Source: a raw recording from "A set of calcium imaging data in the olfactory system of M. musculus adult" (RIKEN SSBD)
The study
In vivo two-photon GCaMP imaging of the adult mouse olfactory system (sensory neuron cell bodies, their axon terminals in glomeruli, and mitral/tufted cells), comparing activity during nasal airflow and during odors at several dilutions.

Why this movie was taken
It is one trial of an odor series in a living, tracheotomized mouse. It shows mitral/tufted cells expressing GCaMP3, probably their dendrites in glomeruli (inferred). Odor: octylamine 1:100 (inferred from the file label), for 12 s; onset is not recorded but is inferred at about 55 s, so offset would be near 67 s. Artificial sniffing, one cycle per 0.6 s (inferred). Both panels show the same 274 x 24 µm strip, 0.66 µm per pixel. Top: fluorescence, gray, fixed contrast, lightly smoothed. Bottom: dF/F against the mean of 48-53 s, 4 µm blur: black no change, red +30%, yellow +80%, white +150% or more, blue -25%, cyan -50%. 294 frames, 0.095 s apart, each the mean of 3 scans, cover 48.0-75.9 s of an 81 s recording. Motion and bleaching are not corrected and detector offset is not subtracted.

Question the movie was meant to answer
Does fluorescence in this strip change around the odor period or with the sniff cycle, and if so when and where?

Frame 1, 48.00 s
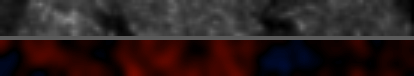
Mitral and tufted cells, the bulb's output neurons, each send a primary dendrite into a glomerulus, where sensory axons carrying one receptor type release glutamate onto it and local interneurons shape the response. GCaMP3 in these cells brightens as calcium enters during depolarization and spiking, but it is too slow to resolve single spikes. The tracheotomy separates breathing from nasal airflow, so artificial sniffs control when odor reaches the epithelium. Octylamine will probe which glomeruli receive amine-sensitive input; in other work, trace amine-associated receptors respond selectively to amines, and their glomeruli are the most amine-sensitive in the dorsal bulb [PMC6056506]. Sniffing alone may also drive the cells, because many sensory neurons respond to airflow pressure.

The cells are now in their pre-odor state, with resting fluorescence filling three mottled territories about 55 to 100 µm wide, separated by dark gaps. That size and texture fit dendritic tufts in neighboring glomeruli, whose median effective diameter in mouse is about 78 µm [PMC12686850], and the gaps are probably vessels or unlabelled tissue. Calcium signal is modestly above its 48-53 s average in the first two territories and near it in the third, while the gap between the second and third reads slightly low. One frame cannot tell whether this is a sniff-phase peak, spontaneous activity, tissue movement or noise; dim gaps are especially prone to false dF/F.

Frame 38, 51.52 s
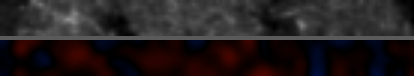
The mitral and tufted cells of the first two presumed glomeruli already follow the artificial sniffs before any odor. Calcium in the first rises and falls once per cycle, peaking at 48.57, 49.14, 49.71, 50.29 and 50.86 s and swinging about 10% from trough to peak. The middle territory moves in step with it, with a swing of about 6-7%, while the third stays almost flat, within about 1-2% of baseline. Averaged over whole sniffs none of the three rises, so the small elevation at 48.00 s was probably one phase of this rhythm.

Airflow alone can drive this: in other work, sniff-locked activity in the olfactory system without odor is traced mainly to pressure-sensitive olfactory neurons [PMC8007577], and mitral and tufted cells lock to the sniff at rest [PMC7378796]. Faint background odor in the air stream could contribute. Tissue movement is a poor explanation, because the dendritic texture shifts by far less than a micrometer and the third territory, in the same tissue, barely pulses. That difference probably means its receptor neurons are less sensitive to airflow, or that its output cells are held quiet by inhibition.

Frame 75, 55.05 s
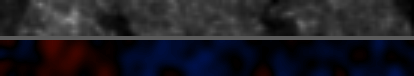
The mitral and tufted cells show no odor response as the inferred onset arrives, but the middle glomerulus drifts downward while the first keeps following the sniffs. Calcium in the first still swings from about -7% to +6% each cycle with its average unchanged, so airflow continues to drive it. The middle territory slips to about -5% by 52.7 s and to an average of -10% around 54.5 s, touching -12% at 54.85 s, then partly recovers to -5% by 55.05 s. Its sniff-driven swing shrinks as it falls. The third remains flat, ending about 3% low.

A fall in both the average and the sniff modulation fits a temporary loss of spontaneous or airflow-driven firing in this glomerulus's dendrites, through weaker input or inhibition by periglomerular and short-axon cells. It starts more than two seconds before the inferred onset, and three repeat trials show no pre-odor dip this deep, so it cannot be assigned to octylamine. Uniform bleaching would not leave the first territory unchanged, but a small local focus shift could still contribute.

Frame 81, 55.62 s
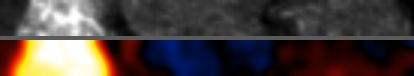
The mitral and tufted cells of the first glomerulus are responding strongly, very probably to octylamine arriving on a sniff. Their dendrites make one more small airflow-driven peak near 55.14 s, fall back close to baseline at 55.24 s, then climb to about +25% at 55.33 s and to +150% or more across much of the territory by 55.62 s. The rise begins slightly ahead of where the next airflow-driven upswing was due and is more than ten times larger, so it is a new input and not a strong version of the resting rhythm.

The whole territory brightens almost together, within a few hundredths of a second, and its dendritic texture stays in place, which argues for calcium entry rather than a focus shift. Sensory axons sharing one receptor probably release a synchronized burst of glutamate, and external tufted cells and dendritic gap junctions may help recruit the whole tuft. GCaMP3 lags, so the firing probably began sooner.

The middle territory remains slightly low, near -5%, as before the rise, so new lateral inhibition is not shown. The third turns positive only at 55.62 s, a jump of about 7% in one sample that exceeds its usual 1-2% variation and may be the start of a response. The slight rise across the first gap may be blurred or out-of-focus light.

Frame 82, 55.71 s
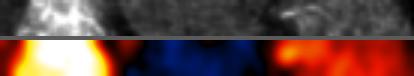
The mitral and tufted cells of the third presumed glomerulus now join the response. Calcium signal climbs from barely positive to about +30%, and up to about +50% locally, across most of their territory within one 0.095 s sample. A thin curved process beside the second gap, probably a dendritic branch at the tuft's edge, brightens most.

The third glomerulus starts roughly 0.35 s after the first, a little over half a sniff cycle, so the same sniff could have driven both. Three repeat trials show the same order with a delay of about 0.3-0.4 s, which makes it a property of the circuit and its input, not chance. Its receptor may be less sensitive to octylamine, its sensory neurons may receive odor later, or early inhibition may delay its output cells; these frames cannot separate them.

The first glomerulus stays at or above +150%, where the display can hide further change. The middle one remains slightly low between two active neighbors, near -7%, which argues against a field-wide brightness artifact but does not yet clearly exceed its earlier dip.

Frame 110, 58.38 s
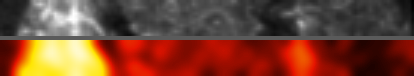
The three presumed glomeruli now follow different time courses, although octylamine is probably still flowing. Mitral and tufted dendrites in the third peak near +125% at 56.1 s, then most fall to about +40% by 57.05 s and near +15% by 57.90 s. GCaMP3 clears slowly, so their firing probably dropped soon after the peak, through receptor-neuron adaptation, presynaptic inhibition or inhibition of the output cells. Dendrites beside the second gap decay later and stay near +40-50%; they may belong to sister cells that keep firing, or to another glomerulus.

The first glomerulus stays strongly active and fires with each sniff: its calcium peaks at 56.28, 56.86, 57.43 and 58.00 s, with dips of about 25% between, and the display limit may hide part of each peak.

The middle dendrites first sink further, to about -11% at 55.99 s, while both neighbors are active. Repeat trials also reach their low point about 0.6 s after the first glomerulus rises, so brief lateral inhibition is plausible, perhaps through short-axon cells linking glomeruli [PMC6565375]; reduced glutamate input would look the same [PMC8059884]. The middle then turns positive from about 56.75 s and reaches +20-25% by 57.7 s. This persists as the third falls, which argues against spilled light. Weak late excitation or release from inhibition could explain it; a small focus shift remains possible.

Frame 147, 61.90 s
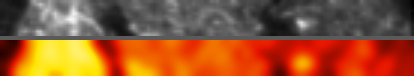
The mitral and tufted dendrites of the middle territory are being recruited slowly while octylamine presumably continues. Averaged over sniffs, their calcium holds near +25% until about 59.3 s, then builds to about +45%, highest beside the first gap. Their response to each sniff grows at the same time, from a swing of about 6% to about 13%, so successive sniffs are becoming more effective. The third territory stays near +10% until about 60.8 s, then rises again to roughly +30% by 61.90 s, so its early decay was not a lasting shutdown.

The first glomerulus fires with every sniff, swinging about 35%, while its average eases only from about +120% to +100%, perhaps as its sensory neurons adapt or inhibition grows. Its decline while the others rise argues against a field-wide brightness change. The middle dendrites peak about 0.1 s after those of the first in each cycle, so the two receive their drive at different moments of the same sniff. Texture holds steady as the middle signal climbs, making a focus shift less likely, though not excluded.

Odor accumulating in the mucus, calcium summing across sniffs, or relief from inhibition could explain the late recruitment. Slowly facilitating glutamate input has been seen in other work, often in weakly responsive glomeruli [PMC8059884]. The dendritic spot beside the second gap holds near +50% while the third is still quiet, supporting separate control.

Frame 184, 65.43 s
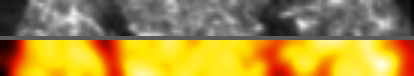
The mitral and tufted cells of all three presumed glomeruli are now strongly active together, so a response that began selectively has become broad while octylamine is probably still flowing. Averaged over sniffs, dendrites in the middle territory climb from about +45% to +75%, with peaks near +85%. Most of those in the third recover from about +25% to +80%, nearing +100% on sniff peaks and more near the outer edge. The thin process beside the second gap, lit in the first response, brightens again, so some of the same dendrites are re-engaged.

All three now pulse with the sniffs. The middle territory's swing grows to about 25%, close to the first's 33%, and the third begins to pulse clearly. They peak in order, the first glomerulus, the middle about 0.1 s later and the third about 0.2 s later, so each glomerulus's output has its own place in the sniff. The shared dip of the first and middle at 64.28 s is one trough of this rhythm, not a failed sniff.

The second rise brings the third back to about three-quarters of its first peak, so lasting receptor adaptation cannot alone explain its early decay; transient inhibition that later lifts, or odor building up in the mucus, fits better. The first glomerulus eases on average from about +100% to +80%, which argues against a field-wide brightness drift.

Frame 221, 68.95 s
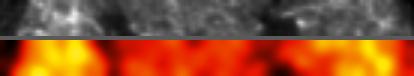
The mitral and tufted cells lose much of their shared drive at the inferred odor offset, then the three territories diverge. The dendrites keep pulsing with each sniff on a plateau through about 67.3 s; the third gives one weaker sniff response near 66.6 s and returns to full size on the next. Averaged activity then halves its way down at about 67.44 s, and by 67.81 s the first and middle read about +35% and the third about +50%. This drop comes 12.1 s after the first glomerulus began to respond, and the same interval of 12.1 s recurs in three repeat trials, so it very probably marks the end of the 12 s exposure. A fall this quick, even with slow GCaMP3, suggests that firing dropped sharply because less odor reached the sensory neurons.

The first glomerulus misses the sniff peak due near 67.65 s, then peaks again at 68.28 and 68.85 s with its average back to about +60%. The middle stays near +33%, and the third strengthens again from about 68.5 s, most along its outer side. Both now peak later in the cycle, about 0.25-0.3 s after the first, so their drive has changed in timing as well as strength. Resting texture holds, and this selective recovery argues against a field-wide brightness change.

Residual octylamine may still drive the first glomerulus, which also responded earliest and so may be the most sensitive; rebound from inhibition or an off-response is also possible.

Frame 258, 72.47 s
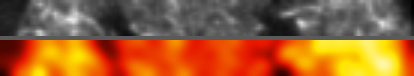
The mitral and tufted cells of the third presumed glomerulus are now the most active, although octylamine should have stopped about 5 s ago. Averaged over sniffs, calcium in the outer two-thirds of the tuft climbs from about +70% to +95% by 70.1 s, then holds near +100-105%, with a swing of about 35% on every sniff. The branches beside the second gap rise with them, from roughly +40-50% to +70-75%, so whatever their separate control earlier, they now share this drive.

The first glomerulus holds near +60% on average, easing to about +56% after 71.5 s, and its sniff response weakens. The middle builds gradually from about +34% to +50%, and its sniff response grows. The third peaks about 0.3 s after the first, half a cycle later, so the two glomeruli now send their output on nearly opposite phases of the sniff.

Calcium falls and is renewed within each cycle, so lingering GCaMP3 signal cannot hold this plateau and the cells must still be firing. Octylamine clinging to mucus or tubing could sustain it, with each sniff carrying it past the epithelium. A late odor offset is unlikely, given the sharp fall about 12 s after the response began. The third outlasting the first weakens the idea that sensitivity alone sets who persists; relief from inhibition or unequal adaptation may also contribute. Stable texture argues against a focus shift.

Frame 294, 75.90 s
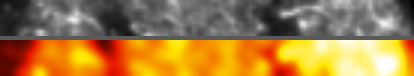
The mitral and tufted cells of the third and middle presumed glomeruli grow gradually more active, 5-9 s after the inferred odor offset, while still firing with each sniff. Averaged over sniffs, calcium in most of the third's dendrites climbs from about +105% to +118%, passing +150% near the outer edge. The branches beside the second gap rise steadily to about +90%. The middle builds from about +53% to +64%, peaking near +80% on each sniff, while the first eases slightly to about +53% and its sniff swing shrinks to about 14%. The third and middle pulse about twice as strongly as the first, and still peak roughly 0.25-0.3 s after it.

Lingering GCaMP3 signal can only fall, so calcium renewed and increased on every sniff implies continued firing. Simple washout of residual octylamine fits poorly, unless falling odor relieves adaptation or inhibition; a rebound or off-response is also possible, and off-responding neurons are known around glomeruli [PMC3578271]. The opposite trend in the first argues against field-wide drift, and stable texture against a large focus shift. Three repeat trials keep the same late ranking, with the third the most active, so it is not a chance event.

The response therefore starts selectively near odor onset, broadens, drops when the exposure should end, and has not ended when the movie stops. Sniff locking is present throughout, and the timing within the sniff differs between glomeruli.

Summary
Mitral and tufted cells collect sensory input through dendritic tufts in glomeruli, and GCaMP3 reports the calcium that enters as they depolarize and fire. Before odor, the first and middle of three presumed glomeruli pulsed by about 10% and 6% with each 0.6 s sniff, while the third barely did, so airflow alone probably drove two of them. From about 55.3 s the first rose to +150% or more, very probably as octylamine-sensitive axons released glutamate. The third followed about 0.35 s later, peaked near 56.1 s and was mostly near baseline by 57.9 s. The middle dipped to -11% at 56.0 s, turned positive from about 56.75 s and built to an average of about +75% by 65.4 s, while most of the third recovered to about +80% and the first eased to about +80%. All three dropped steeply near 67.4 s, then diverged. By 75.9 s most of the third averaged about +118%, the middle +64% and the first +53%, and all still pulsed with the sniffs. Changing excitation, adaptation and local inhibition probably set these separate courses, but the movie cannot separate their contributions.

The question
The movie answers both parts. Fluorescence changes around the inferred odor period: the first territory from about 55.3 s, the third from about 55.6 s, and the middle from about 56.75 s after a brief dip. The drop near 67.4 s comes 12.1 s after the first rise, and the same interval recurs in three repeat trials, which supports the inferred 12 s exposure. Activity then persists or grows through 75.9 s, while the gaps change much less. Fluorescence also follows the sniff at 1.67 cycles per second: before odor in the first two territories, during odor in all three, and after odor most strongly in the third. Stable texture and opposite trends between territories argue against field-wide drift, tissue motion or a large focus shift. Attribution to octylamine still rests on inferred timing, and none of the trials compared is a blank.

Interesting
1. The third glomerulus responds, falls nearly silent and recovers during presumed constant odor (55.7-65.4 s), while dendrites beside the second gap stay active. Repeat trials show the same early decay and recovery of the tuft. Transient inhibition may interrupt its output, but adapting and then growing glutamate input would look the same. Imaging its sensory axon terminals alongside the output cells, with and without GABA receptor blockers, would separate input from local circuitry.

2. Activity rises again in the third and middle glomeruli after the inferred offset (68.5-75.9 s). This could be an off-response, relief from inhibition or lingering amine. I am confident of continued sniff-driven firing and fairly confident that delivery had ended, but not that the nose was free of odor. A photoionization detector, blank trials and longer recordings would test it.

3. Each glomerulus has its own timing within the sniff, and odor changes it. The first two peak together before odor. During odor the middle and third lag the first by about 0.1 and 0.2 s, and afterwards by about 0.25 and 0.3 s, in all four trials compared. The timing could carry odor information, or follow from weaker drive taking longer to reach threshold. Confidence in the shifts is high, in their cause low. Recording nasal pressure and varying sniff rate and odor dilution would test it.

